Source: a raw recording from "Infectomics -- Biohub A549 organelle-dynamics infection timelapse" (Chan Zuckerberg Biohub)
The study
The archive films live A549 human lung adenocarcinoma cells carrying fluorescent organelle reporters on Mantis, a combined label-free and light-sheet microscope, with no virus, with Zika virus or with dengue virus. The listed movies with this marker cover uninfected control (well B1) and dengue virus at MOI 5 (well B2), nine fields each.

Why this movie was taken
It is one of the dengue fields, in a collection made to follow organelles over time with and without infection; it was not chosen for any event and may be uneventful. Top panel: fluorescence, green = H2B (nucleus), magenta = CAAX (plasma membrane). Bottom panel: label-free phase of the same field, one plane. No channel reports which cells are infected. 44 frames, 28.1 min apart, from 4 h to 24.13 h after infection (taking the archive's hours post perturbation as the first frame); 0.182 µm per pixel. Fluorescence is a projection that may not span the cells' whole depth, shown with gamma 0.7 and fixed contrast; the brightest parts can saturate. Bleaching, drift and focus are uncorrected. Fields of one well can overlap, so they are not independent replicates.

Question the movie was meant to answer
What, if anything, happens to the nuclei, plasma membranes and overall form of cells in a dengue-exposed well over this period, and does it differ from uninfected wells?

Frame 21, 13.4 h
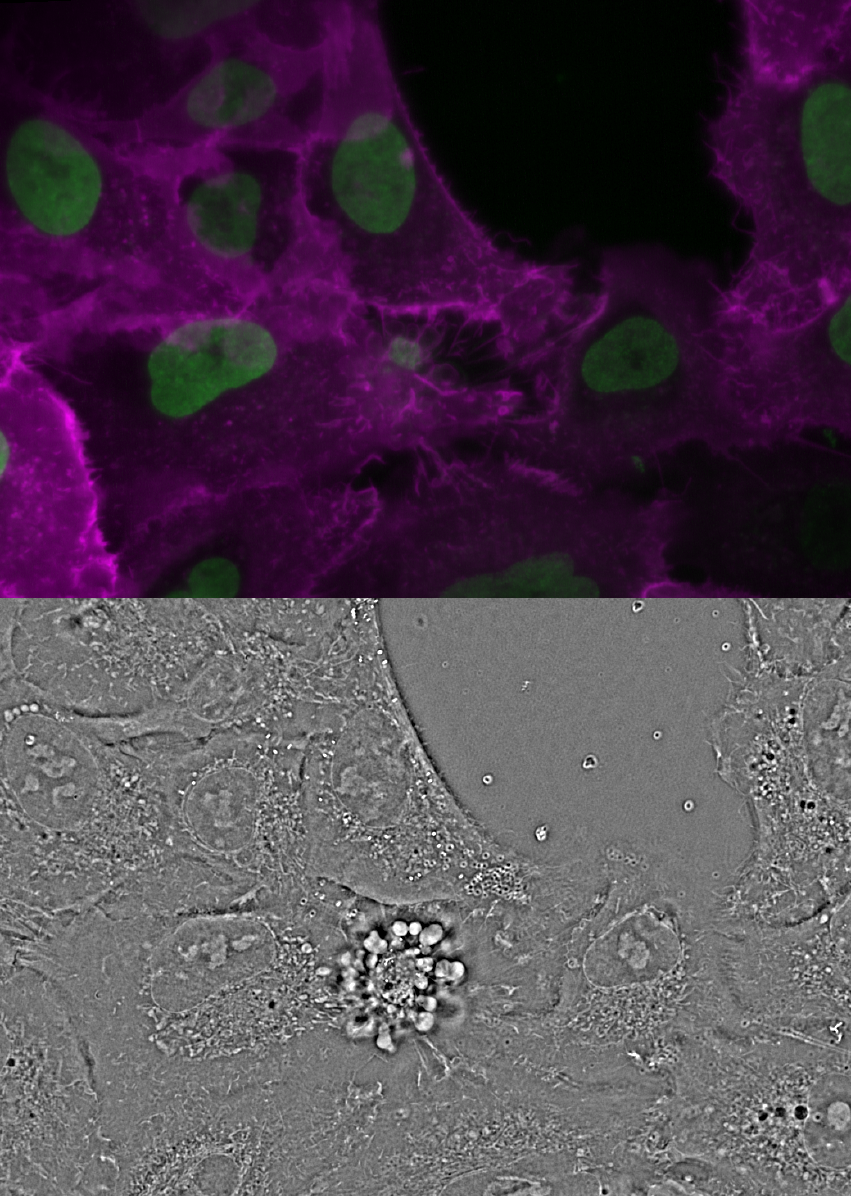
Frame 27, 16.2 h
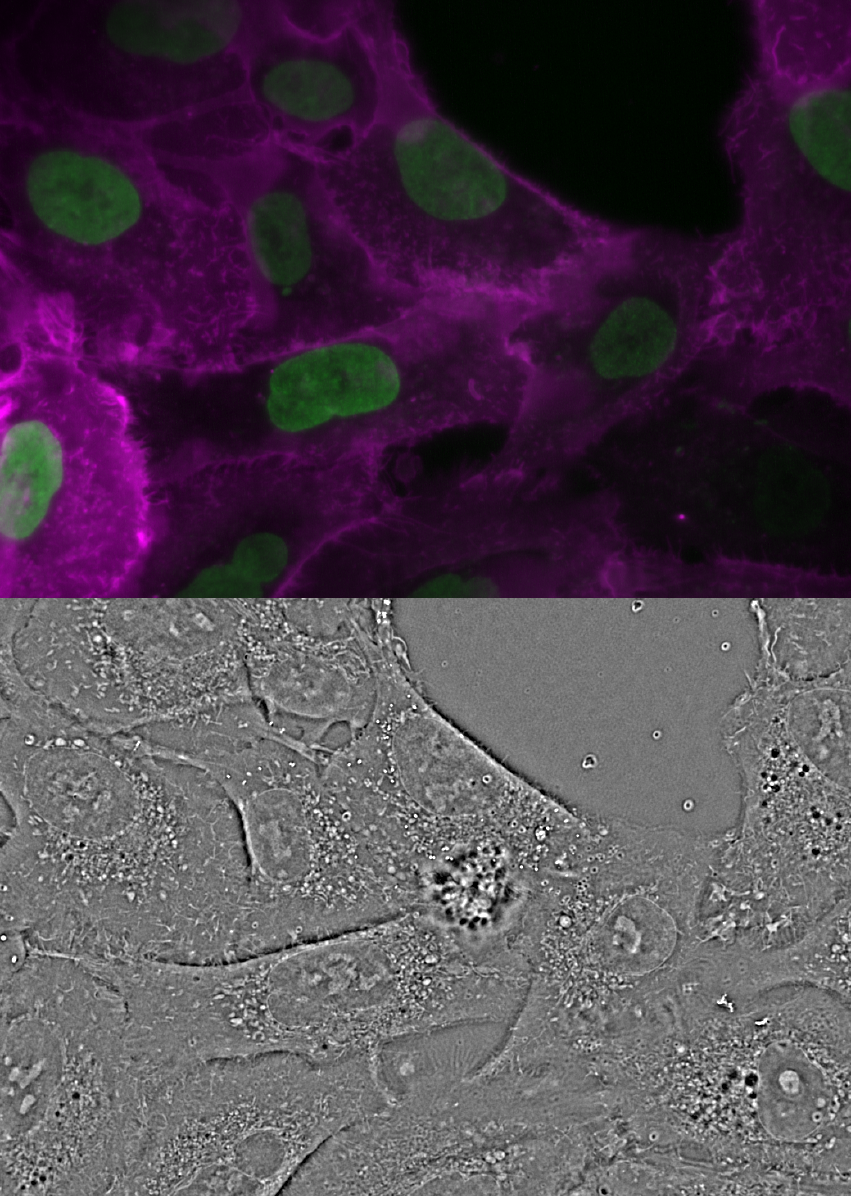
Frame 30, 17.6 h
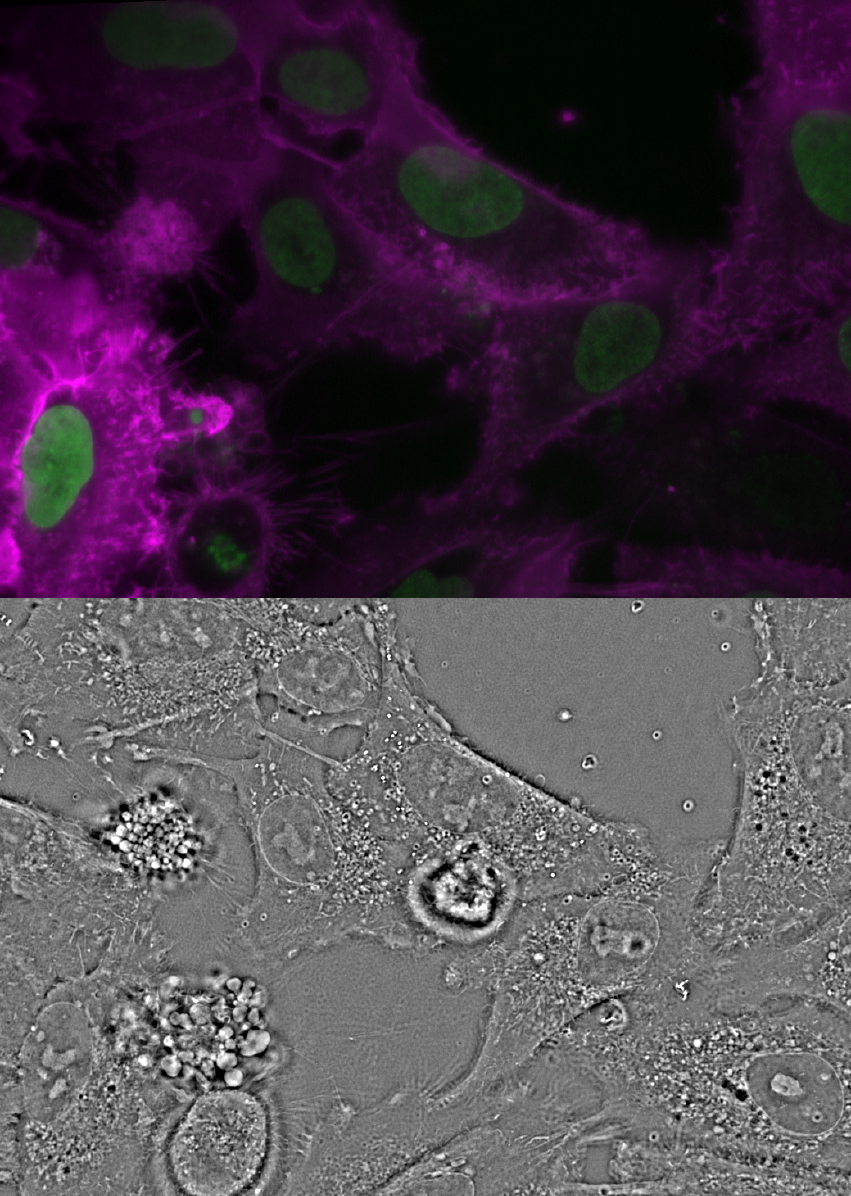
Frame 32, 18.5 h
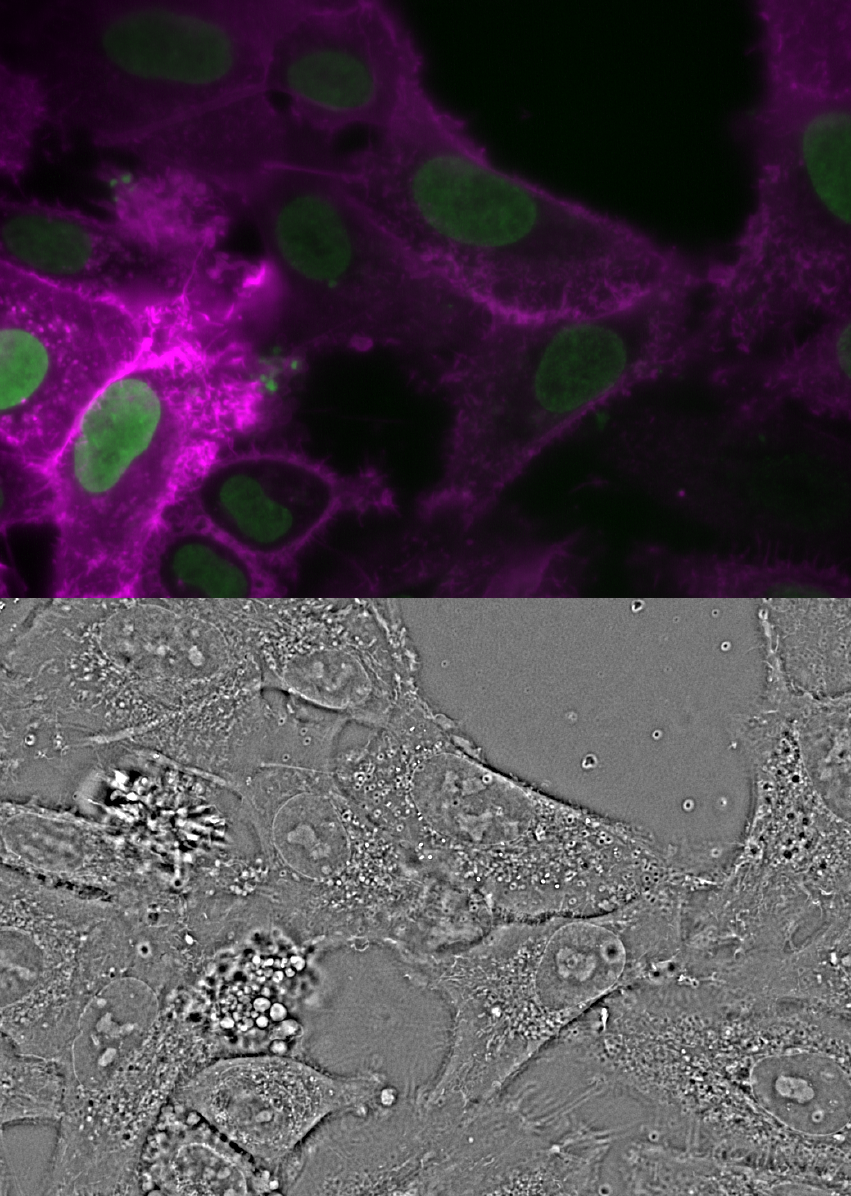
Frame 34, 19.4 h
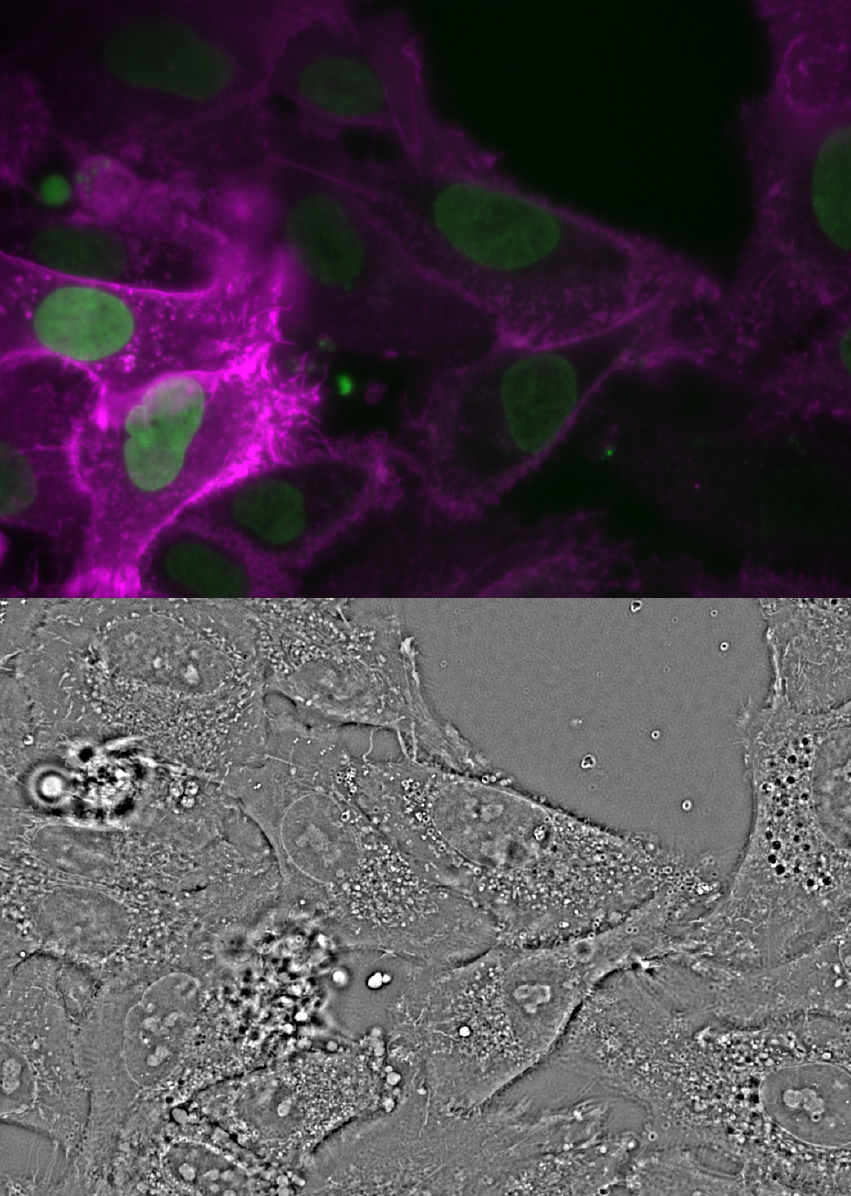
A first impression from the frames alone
A cell that migrated under a corpse dies in the same frame interval as its upper neighbour. Seen: the central cell collapses by 13.4 h. The broad left cell's nucleus travels toward the site, then it and the large cell above collapse between 16.6 and 17.1 h, while cells farther off stay flat. The corpse itself loosens and sheds H2B puncta at 16.6 h, just before. Known: late apoptotic cells can leak their contents, and dying neighbours or local infection can cluster death. Inference: a leaking corpse, a shared infection focus, shared lineage or a well-wide stress could each give a paired collapse. The background predicts none of these, and reported dengue death in A549 is mostly later. Three events in one field could also be chance.

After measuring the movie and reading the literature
Two touching cells die together; probably chance
In a dengue-exposed well, two touching human lung cells collapse within the same half hour, but deaths were so frequent in the three fields checked (13 events, against no clear one in three uninfected fields) that about one such coincidence is expected by chance, so it does not show that one death caused another.

Untested first: the decisive test, shuffled positions over all fields, was not run, and no caspase, membrane-integrity or infection signal exists here. Causes are therefore inference.

What happens. In this dengue-exposed field a flat central cell becomes a blebbed ball between 12.9 and 13.4 h. In the single interval 16.6-17.1 h the broad cell to its left and a large cell touching that one both contract, bleb, break up their H2B signal and leave retraction fibres. The pair is real, 2 of 2 cells, in both fluorescence and phase. It looks like apoptosis; that is by form only. 'Together' means within 28 min.

The story around it is weaker. The left nucleus was already travelling rightward before the first death and stopped 33 µm short of the corpse; only the cell's tip reached it. H2B specks do become visible at 16.6 h. The left nucleus was notched at 16.2 h, but its area then was back at its earlier level, so I cannot say it changed before the specks. A leaking corpse predicts that the closest cells die. Of 11 nuclei ranked by distance, the two nearest survive, the left victim is third and the upper victim tenth. That speaks against a leak for the upper cell and leaves it open for the left one.

Is the pairing unusual? I scored 13 collapses in three dengue-well fields and no clear one in three uninfected fields. At that rate one same-interval pair within a field is expected and one is seen (P=0.66). One onset in another field is uncertain by a frame; moving it would make two pairs, still not rare by a rough Poisson estimate (about 0.26). The high death rate is thus sufficient. The touching of the two cells adds weight that these few events cannot measure, and a shared infection focus, lineage or pressure from a bright neighbour stays possible.

A side lead goes against pure independence: deaths coincide across fields more than expected (8 pairs against 3.2, P=0.022). It was noticed after looking, in one well, with a weak overlap check. It deserves a count in all nine fields, no more.

Against print. There is no source paper. Apoptosis of dengue-infected cells is stated for this system in PMC4697809, and spread of apoptosis from dying cells is shown in fly and mouse tissue by PMC3779319. This movie adds no evidence for spread. The excess of deaths belongs to three fields of one well against three of another, so well and virus cannot be separated.

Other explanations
(1) Well-wide pulse or synchronised infection clock, about 15%. FOR: four deaths in three fields at f29, two in two fields at f21, two in two fields at f32; pooled same-frame pairs 8 against 3.2 expected, P=0.022. AGAINST: noticed after looking, window chosen from the data, uniform hazard assumed, one well; field-overlap check has low power, because its positive control matched well (above 0.6) in only 4 tiles and static dust matches contribute. (2) Shared local cause for the touching pair (infection focus, or the bright CAAX cell beside both at f27-29), about 12%. FOR: shared border and shared bright neighbour. AGAINST: no infection marker; another nearby cell divides at f30-31. (3) Leak from the first corpse, about 8%. FOR: the left cell's tip touches it, and specks become visible one frame before. AGAINST: two nearer nuclei survive and the upper victim is tenth of 11 by distance. (4) Sister cells, about 5%: lineage before filming unseen. (5) Light or handling damage alone: not excluded, but B1 with the same stated layout, scale and timing shows no clear collapse.

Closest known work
PMC3779319 (opened), nearest opened: apoptotic cells induce apoptosis of others via Eiger/TNF in fly wing discs, with TNF needed for cohort death in mouse hair follicle. Same: grouped deaths. Differs: perturbation in tissue, no virus; nothing here shows signalling. PMC4697809 (opened by passages): dengue in A549; cell death not prominent in a low-MOI time course, infected cells stated to undergo apoptosis; no neighbour-death analysis in the passages read. PMC7810730 (search abstract only): clustered rapid apoptosis in Aedes midgut within 2 h of dengue infection; different host and timing. PMC7150866 (abstract only): bystander apoptosis with La Crosse virus. PMC12528690 (abstract only): apoptotic retraction leaves substrate-bound footprints, resembling the fibres at f29. Left as new: nothing established; only the unproven time coincidence across fields.

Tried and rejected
Artefact: focus jump, splice or repeated frames (a check differences non-zero; neighbours sharp in both panels). Projection: it can hide depth and so who lies under whom, so 'under the corpse' cannot be settled, but collapse is seen both in the projection and in the single phase plane, so projection did not create it. The 28-min interval does create part of the 'same time': the two deaths could be up to 28 min apart. Automatic blob detection: false blobs from edges and mitotic cells, so deaths were scored by eye, not blind. Automatic nuclear counts unstable under bleaching; not used. Controls: rounding cells mostly divide and respread; a few small rough rounded bodies late in other8 (f41-44) and a round cell at the lower-left edge of other9 (f44) were read as mitotic or daughter cells but not zoomed, and not every control frame was viewed. Corpses entering at the edge (other3 f23-24) and one present from f1 in other2 were excluded. An earlier draft said the three nearest cells survive; the left victim is in fact third nearest, corrected here.

